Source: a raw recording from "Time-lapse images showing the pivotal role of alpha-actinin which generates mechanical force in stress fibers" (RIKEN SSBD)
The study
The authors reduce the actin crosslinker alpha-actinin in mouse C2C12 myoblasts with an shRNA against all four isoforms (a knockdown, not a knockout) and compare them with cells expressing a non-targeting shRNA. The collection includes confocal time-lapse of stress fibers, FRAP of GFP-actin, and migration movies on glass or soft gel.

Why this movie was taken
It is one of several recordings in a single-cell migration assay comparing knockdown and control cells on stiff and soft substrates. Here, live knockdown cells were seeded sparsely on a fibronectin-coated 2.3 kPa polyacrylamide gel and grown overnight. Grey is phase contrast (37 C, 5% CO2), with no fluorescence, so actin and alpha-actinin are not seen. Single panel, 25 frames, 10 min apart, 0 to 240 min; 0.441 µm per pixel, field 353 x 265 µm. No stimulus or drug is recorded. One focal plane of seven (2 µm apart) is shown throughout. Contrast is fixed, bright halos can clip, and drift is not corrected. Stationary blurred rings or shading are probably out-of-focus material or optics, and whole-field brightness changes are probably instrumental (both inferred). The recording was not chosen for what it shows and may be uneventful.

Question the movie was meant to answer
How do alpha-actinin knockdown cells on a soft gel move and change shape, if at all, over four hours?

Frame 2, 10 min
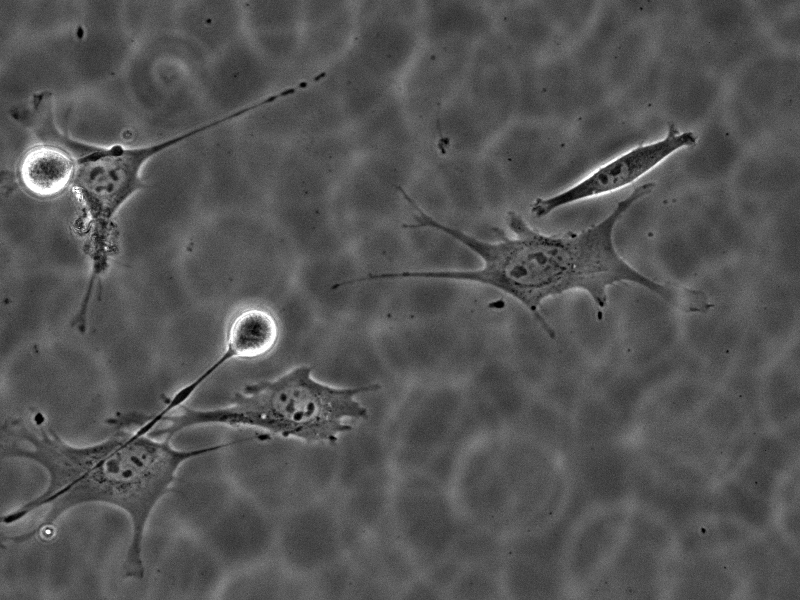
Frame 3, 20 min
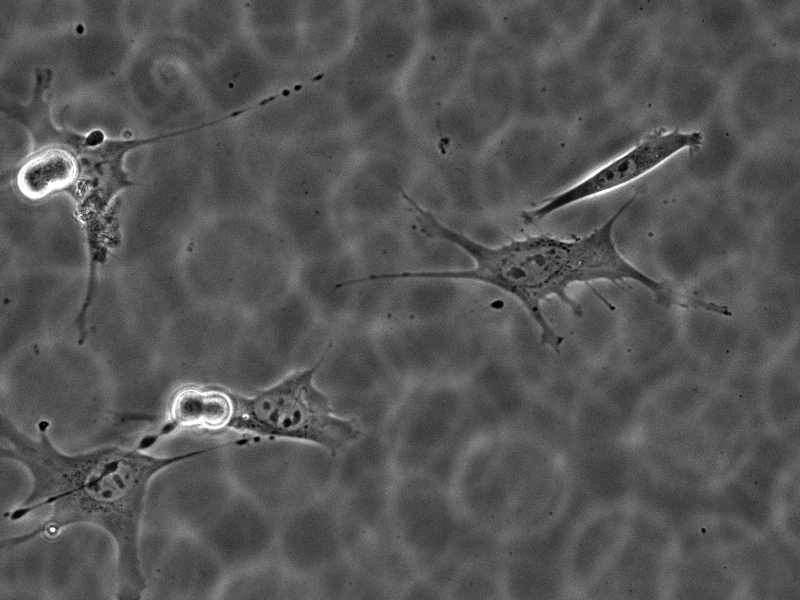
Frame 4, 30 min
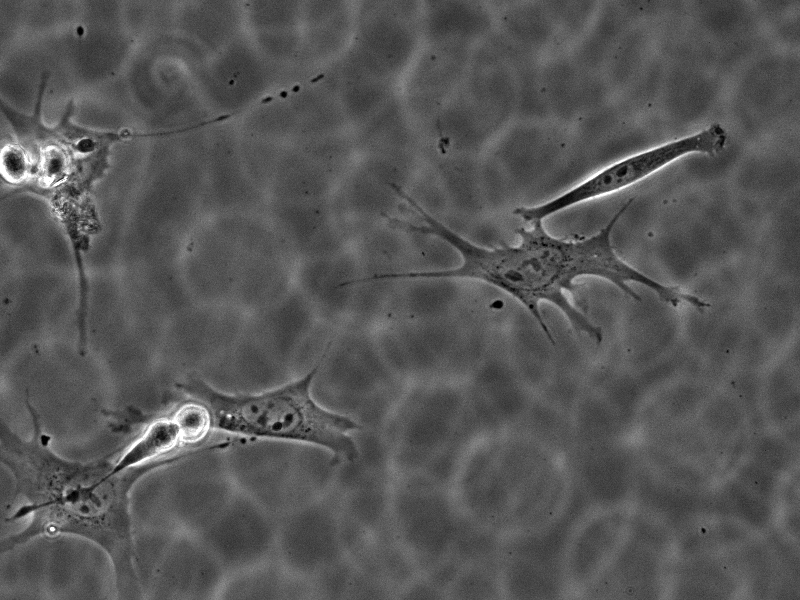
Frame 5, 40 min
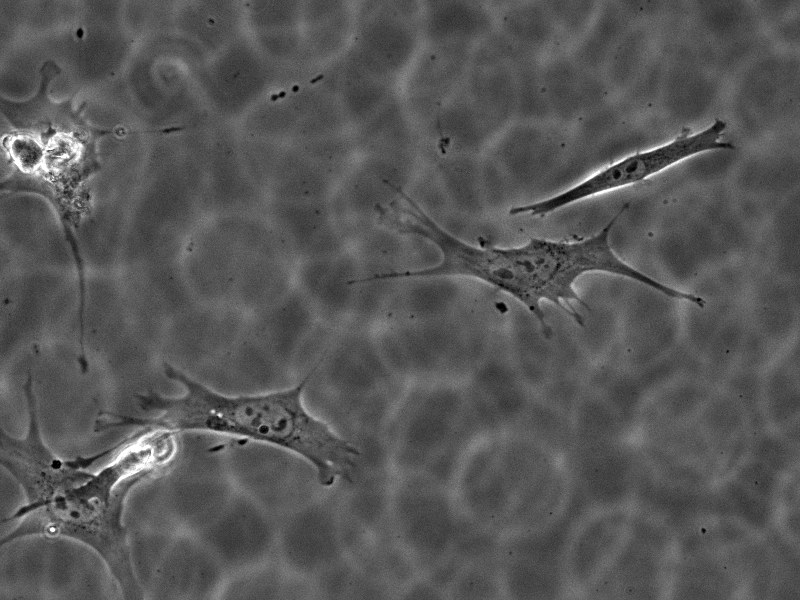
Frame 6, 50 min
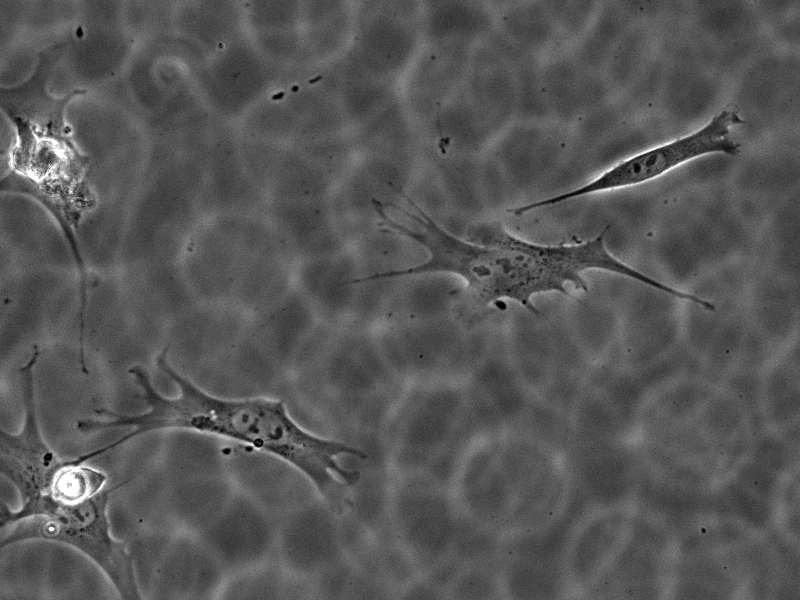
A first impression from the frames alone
A cell in cytokinesis is hauled tens of micrometres along its surviving tail. The rounded cell moves about 45 µm toward its tail anchor between 10 and 20 min while it is furrowing. The daughter pair keeps moving the same way until 50 min. This exceeds most steps of the interphase cells nearby. The tail shortens and beads, which suggests a contractile or elastic tether. The flat cell beneath moves its nucleus the same way by only about 13 µm at 20-30 min, so carriage explains part at most of that later step. Division here relocates the cell as well as duplicating it.

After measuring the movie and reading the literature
Dividing cell reeled in along its old tail
In one of four cell divisions seen, a muscle precursor cell that had rounded up but kept one long tail moved about 42 µm towards the tail's end in ten minutes as the tail shortened; why the tail shortened was not tested.

What is missing comes first. The cause needs a cut tail, blocked myosin or measured force, none possible on these files, and neither control movie contains a division, so nothing links this to alpha-actinin.

What is seen is one striking case among four divisions in six movies. A teardrop-shaped knockdown myoblast rounds up by 10 min, keeping one long tail that crosses a flat neighbour to a knob about 133 µm away. By 20 min it is furrowed and has moved 41.8 µm, within 19 degrees of the line to the knob. Background and debris stay still, and the knob drifts 3 µm, so the straight-line tether has shortened by about 41 µm. One fixed focal plane is shown, without projection; focus and halo errors could not make this size of step.

Several measurements cut against simple hauling. The flat neighbour moves 12 µm the same way during the large step and 15 µm in the next, when the divider moves only 12 µm, so carriage can explain all of that second step. Between 20 and 30 min the tail nearest the body does not shorten. The movement points slightly closer to a contact beside a second flat cell than to the knob. From 30 min the leading daughter has a cone and ruffles, and the 40-50 min step rests on uncertain identity.

The other divisions give weak support. A second one-tailed divider (0207_12) moves 11 µm toward its tail while the tip slips 14 µm toward the body: 2 of 2 in direction, but within the range of interphase steps (up to about 24 µm). A divider without a tail moves 2.5 µm while furrowing, later 6.7; one tethered on both sides moves 5-7.5 µm, away from its longer tail. Large transport is thus 1 of 4.

The record does not mention division; the source paper was unavailable, and passages of a review by its likely authors do not treat it. The nearest paper opened, PMC7614879, shows retraction fibres anchoring mitotic cells, guiding daughters and breaking under contractility. What is left as new is the length of one cell's ride along one tail. I take it as a new case of known tether mechanics, about 65% likely to be tail shortening for the main step. Cutting the tail at rounding, imaged every 30 s in control and knockdown cells, would decide it.

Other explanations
1) Carriage by neighbours. For: the flat cell's nucleus moves 11.9 and 15.4 µm the same way at 10-20 and 20-30 min; the second flat cell 7.1 µm. Against: 41.8 µm is over three times either. It can account for all of the 12.4 µm at 20-30 min. Sole cause of the large step about 5%; contributor about 50%.
2) Active respreading by the leading daughter. For: cone and ruffles at 30-40 min; the tail-side daughter of 0207_12 does it too. Against for 10-20 min: both lobes are round at 20 min. About 60% for 30-50 min; about 7% for the large step.
3) Pull by a nearer contact at the tail's kink beside the second flat cell. For: 13 degrees from the step direction against 19 for the knob; the cell stops close by. Against: the tail beyond it also shortens at 20-40 min. About 15%.
4) Medium flow or stage motion swinging a loosely held cell. Against: debris still, tail not slack, the other round cell moves 2.5 µm. About 6%.
5) Rounding geometry. It may explain 16.9 µm at 0-10 min, but the cell is already a sphere at 10 min. About 2% for the large step.

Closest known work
Nearest: PMC7614879 (passages opened). Mitotic cells stay anchored by retraction fibres, daughters respread along them, contractility can sever them, and displacement rises with Ras. Same: loaded mitotic tethers guide daughters. Left as new: one cell carried about 42 µm along a single tail, on a soft gel, with the cause untested.
PMC7619237 (passages opened): elongated cells retain processes through division; in vitro, highly elongated cells retract more to become spherical. Differs: full rounding with displacement along a tail here.
PMC10104879 (passages opened): mitotic cells weaken matrix adhesion and strengthen adhesion to neighbours; supports the loose body and the neighbour rivals; no transport in the passages read.
PMC7521479 (passages opened): spindle movement seemingly uninfluenced by retraction fibres; concerns the spindle.
PMC4910015, PMC10165398 (search openings only): edge retraction and spindle axis; rounding after partial adhesion loss.
Recoil of migrating-cell tails is established knowledge (recalled, not tested).

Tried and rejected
Stage drift rejected. Carriage by the flat cell rejected as sole cause of the 10-20 min step only. 'Every divider moves this far' rejected: 3 of 4 did not. Knockdown specificity not testable: no division in two control movies.
Could processing have produced it? No projection or averaging is used: one fixed focal plane of seven in the main movie. Rounded cells sit partly out of focus and halos blur centroids, probably by a few µm (inferred), not 42. The left field edge hides anything beyond the knob; 10-min sampling hides the path and speed. The plane change affects only 0207_6, at 60 min, before its rounding.
Template matching failed on the flat cell after 20 min and is doubtful for the motile control cell. Mask centroids that included tail (0207_12 frames 8-9; 0207_11) were replaced by lobe positions from a grid.

